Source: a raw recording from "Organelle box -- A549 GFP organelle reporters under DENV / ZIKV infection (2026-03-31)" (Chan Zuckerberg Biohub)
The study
Live A549 human lung adenocarcinoma cells, each well carrying one GFP-tagged organelle marker, were imaged in 3D on a spinning-disk confocal in two uninfected replicate wells and in wells given dengue or Zika virus. The collection follows organelles and cell shape over time with and without infection. For this marker, uninfected wells A4 and B4 and dengue well C4 are listed.

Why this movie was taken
It is one uninfected control field, from well B4, to be compared with dengue fields. Nobody chose it for what it shows. Left panel: GFP-tagged PEX3, a peroxisome marker, as the archive's maximum projection, which may not span the full cell depth; gamma 0.7, fixed contrast, bright parts can saturate. Right panel: the same field in label-free phase, one plane, reconstructed from brightfield. There are only 4 frames, at 0, 6, 12 and 18 h after the first frame; 0.352 µm per pixel. Cells can move, divide or detach unseen between frames. Bleaching, drift and focus are not corrected. There is no nuclear or infection channel. Fields of one well may overlap and are not independent replicates.

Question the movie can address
In uninfected cells, do the number, distribution and brightness of PEX3-GFP spots, and the cells' number, shape and arrangement, change over 18 h, and if so how?

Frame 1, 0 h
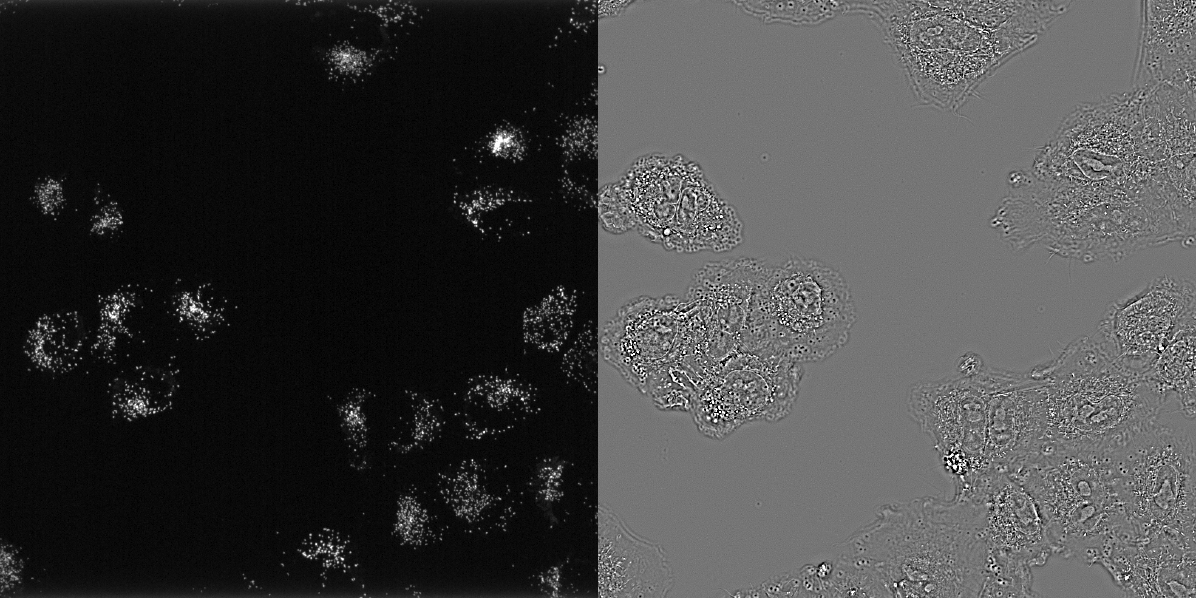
These A549 cells carry PEX3-GFP, which marks peroxisomes: small single-membrane organelles that shorten very-long-chain fatty acids, begin ether-lipid synthesis and break down hydrogen peroxide. PEX3 sits in their membrane and docks PEX19, the chaperone that delivers other peroxisomal membrane proteins. From other work, mammalian peroxisomes are positioned along microtubules, multiply by growth and fission, and are removed by pexophagy. They also carry some of the antiviral adaptor MAVS, and flavivirus capsid proteins have been reported to bind PEX19 and reduce peroxisome numbers. This uninfected field therefore shows how much the population shifts without virus.

At the start, the cells are attached and mostly well spread, growing as epithelial islands (a compact pair, a group of about four, a larger sheet) with open substrate between them for migration and growth. PEX3-GFP is confined mainly to many discrete puncta with little diffuse signal, so most of the tagged protein appears to be on peroxisomes. The puncta largely spare the nuclei, and in several cells they crowd on one side of the nucleus and thin toward the periphery, probably reflecting microtubules focused near the centrosome. Neighbours differ in crowding and brightness, so cell-to-cell variation exists before any time has passed; the brightest cluster may combine overlapping peroxisomes with higher expression.

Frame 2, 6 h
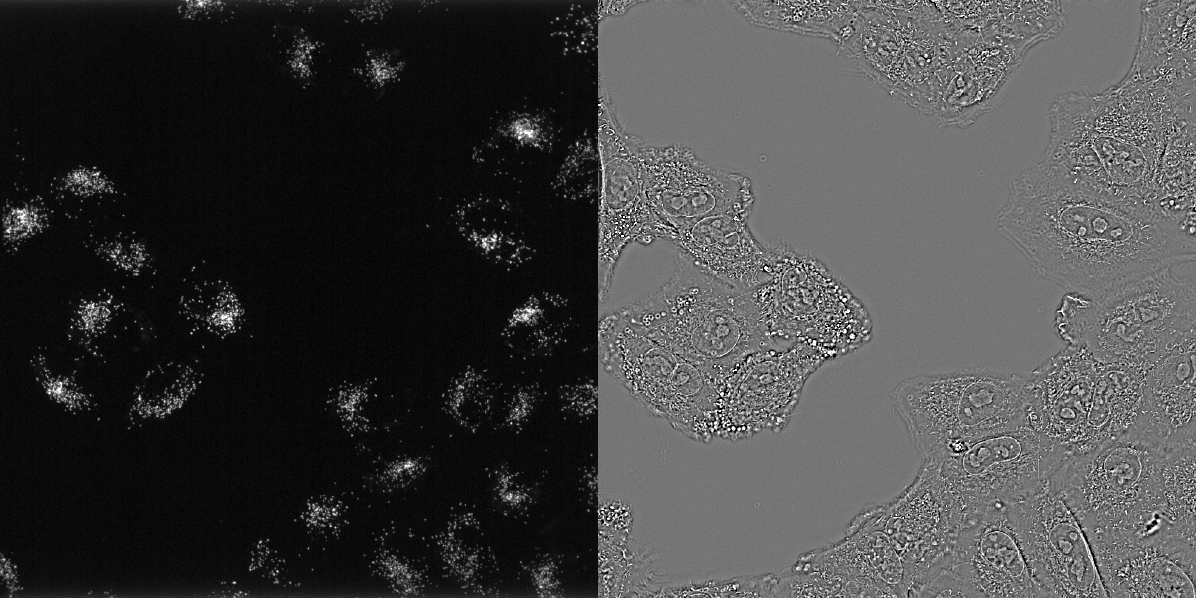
The islands are spreading and joining while each cell keeps its peroxisomes but rearranges them. The formerly compact pair has flattened and now touches the four-cell group, with a further cell occupying the edge beside it, probably the neighbour partly visible at 0 h. This fits lamellipodial spreading and migration followed by new cell-cell contact, though six-hour gaps hide the path. Separate peroxisome sets rise from about 22 to about 30, several of them newly at the field's edge, so some cells have probably migrated in.

In the four-cell group, the two lower cells and the middle one keep PEX3-GFP puncta on the outward side of the nucleus, where most already lay at 0 h, now as tight crescents in the lower two. The right cell is the one that clearly changes: its cluster has passed from the inward side of the nucleus to the side facing the free edge, where phase also shows rounded, bleb-like beads along the margin. Motors probably carried its peroxisomes along microtubules as the centrosome shifted; rotation or displacement of the nucleus alone could also do this. The lower left cell now seems to hold two touching nuclei beside one shared crescent, so it may have divided recently or be binucleate. The puncta remain discrete, with no general loss or brightening, so fission and turnover may be near balance. In the upper island, two puncta clusters lie where one dominated, which could reflect division or a neighbour moving in.

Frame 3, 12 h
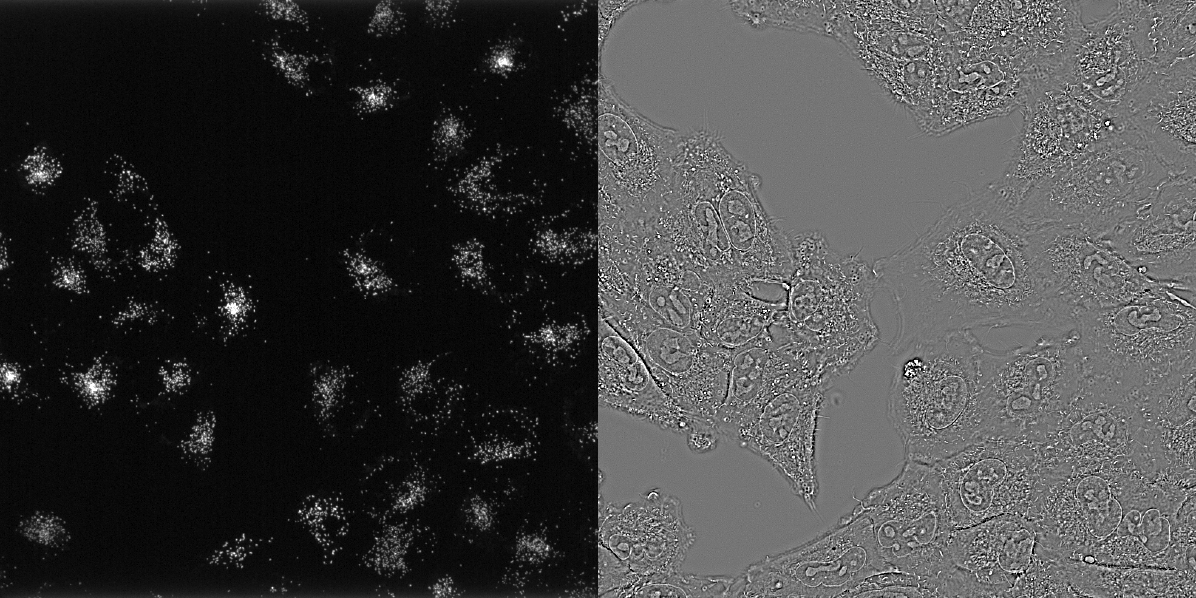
The monolayer is closing while the left island becomes more crowded. The open substrate inside that island has shrunk to a small gap, and about 11 or 12 separate peroxisome clusters occupy an area that held about seven. At least two of these lie at the field's edge and probably belong to cells that have moved in. Division may add others: two neighbouring cells, parted by a sharp cleft, now lie near where one cell seemed to hold two nuclei at 6 h. The narrow, paired nuclei higher in the island are weaker evidence, because the two cells of the former compact pair already lay side by side there. No mitosis is visible. The upper island now joins the right-hand sheet, where a broadly spread cell extends a thin lamella that just reaches the left island at one corner, consistent with actin-driven migration into free space.

PEX3-GFP remains punctate, without general loss or brightening. Some cells in the crowded island carry small or sparse sets, which could reflect partitioning at division, lower expression or limited projection depth. The crescents of 6 h have largely given way to compact juxtanuclear clusters and partial rings, yet the cell at the island's outer tip, probably the same right-hand cell, still holds its cluster on the outward side. Peroxisome polarity therefore looks changeable in some cells and steady in others, probably following microtubule and nuclear repositioning as contacts change, although cell identities cannot be traced securely.

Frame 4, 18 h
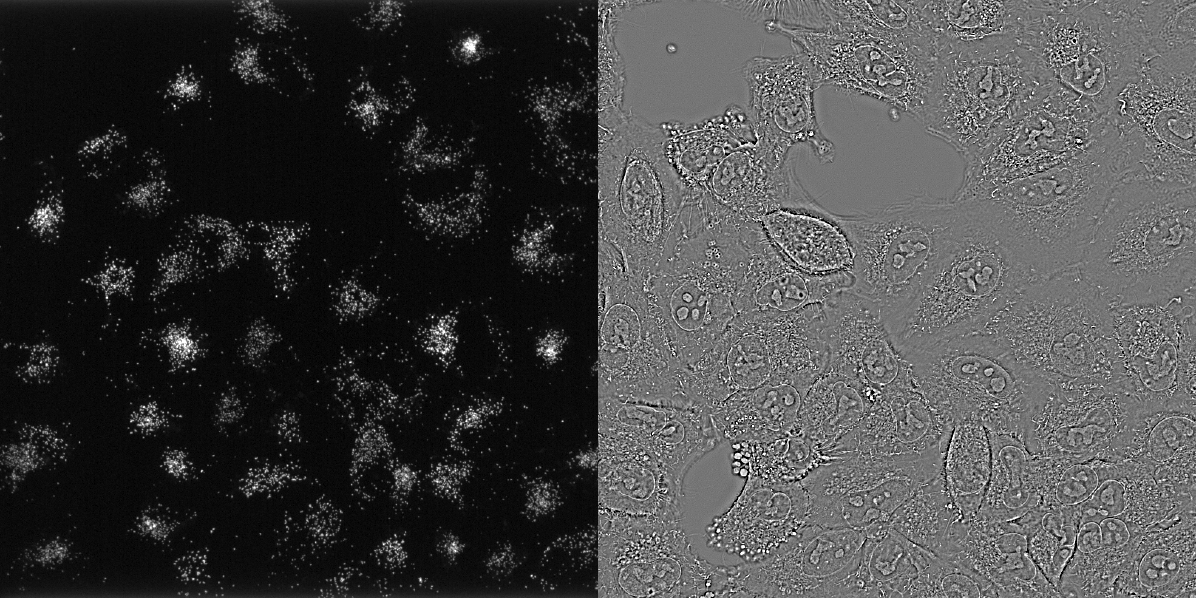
The separate islands have merged into a nearly continuous epithelial sheet, leaving only a few pockets of bare substrate, about a tenth of the field. The left island and right-hand sheet now meet broadly, and the small gap inside the left island has closed. More cells, rather than larger ones, account for much of this: separate peroxisome sets rise from about 38 to 47, roughly in step with the area covered, so division and entry from outside probably filled the space, with migration distributing the cells.

Several cells are narrow and sharply outlined. In one oval cell beside the largest gap no nuclear outline can be made out and the puncta form a broad arc through the body, so it may be entering mitosis; a second keeps part of a nuclear outline with puncta mostly to one side of it, and a third keeps a compact cluster, so these may simply be squeezed by neighbours. A few cells beside the remaining gaps carry rounded, bleb-like protrusions, and one also trails fine retraction fibres, which may reflect contractile retraction or local stress, yet puncta persist there.

PEX3-GFP remains punctate, with compact clusters beside dimmer sets and broad perinuclear arcs. Over 18 h, crowding and peroxisome placement change clearly, but detected puncta rise about twofold along with the cells, so no field-wide loss per cell is evident. Dengue comparisons should therefore account for cell density and cell-to-cell variation; crowded puncta merge, so a modest change per cell would need 3D segmentation.

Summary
PEX3-GFP marks peroxisomes, which A549 cells probably position by microtubule motors and maintain through growth, fission and pexophagy. At 0 h the cells form separate epithelial islands, each cell carrying discrete puncta that mostly spare the nucleus and often crowd on one side. By 6 h the compact pair has flattened and joined the four-cell group, where peroxisomes mostly lie on the outward side of the nucleus, as most already did at 0 h; in the right cell they have switched to that side. By 12 h the left island is more crowded, its internal gap has nearly closed, the upper island has met the right-hand sheet, and a thin lamella just bridges to the left island. By 18 h the islands form a nearly continuous sheet with a few bare pockets. Covered area and cell number both roughly double, so division and entry from outside, more than cells becoming larger, probably filled the space; no mitotic figure is clearly identifiable, though one oval cell at 18 h is a candidate. Throughout, PEX3-GFP stays punctate, so the cells keep a recognisable peroxisome population while its arrangement changes.

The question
Partly answered. Cell number and arrangement change clearly: separate peroxisome sets rise from about 22 to 30, 38 and 47 at 0, 6, 12 and 18 h, a hand count that includes cells cut by the field's edge, and bare substrate falls from about 52% to 43, 26 and 11% of the field. Two other uninfected fields, one from each well, filled to a similar extent. Cell shape changes too, from a compact pair (0 h) to flattened, packed and some narrow cells (18 h). Peroxisome distribution shifts among crescents (6 h), juxtanuclear clusters and arcs (12 and 18 h), but as a mixture without one field-wide trend. Detected puncta rise about 2.1-fold, from roughly 1,400 to 2,900, along with the cell sets, so detected puncta per set stay near 55 to 65. Typical punctum brightness changes by less than a tenth on the display scale, with no such fall in the two other uninfected fields. Crowded puncta merge, so these are lower limits; modest changes per cell remain unresolved because of overlap, bleaching, focus and limited projection depth.

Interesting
1. In the four-cell group, peroxisomes lie on the outward side of the nucleus in three cells at 0 h, and the right cell's set moves to its free-edge side by 6 h; at 12 h the cell at the island's outer tip, probably the same one, still shows this while others become more compact. Centrosome or nuclear polarity may follow free edges, but four cells could also agree by chance. Confidence is low to moderate for the pattern, low for the cause. Test with centrosome, microtubule and nuclear labels at minute intervals, with and without nocodazole.

2. At 18 h, one oval, sharply outlined cell shows no nuclear outline and has puncta in a broad arc through its body. It may be entering mitosis. In another uninfected field of this well, a rounded cell with what looks like a metaphase plate has its puncta spread around the plate, which fits; in HEK293 and HeLa cells, by contrast, mitotic peroxisomes were reported to cluster at the spindle poles [PMC2633614]. A second oval cell keeps part of a nuclear outline and may only be squeezed. Confidence is low. Test with a DNA label and faster imaging.

3. A compact, bright cluster appears in the upper right at every time. It is the brightest in the field at 0 and 6 h, but other clusters match or exceed it at 12 and 18 h, and between 6 and 12 h two compact clusters lie equally far from its earlier place, so one cell or lineage is unproven. It could reflect high PEX3-GFP expression or tight peroxisome packing. Confidence is moderate for the bright cluster, low for identity. Test by tracking cells and comparing PEX3-GFP with PMP70 or catalase staining.

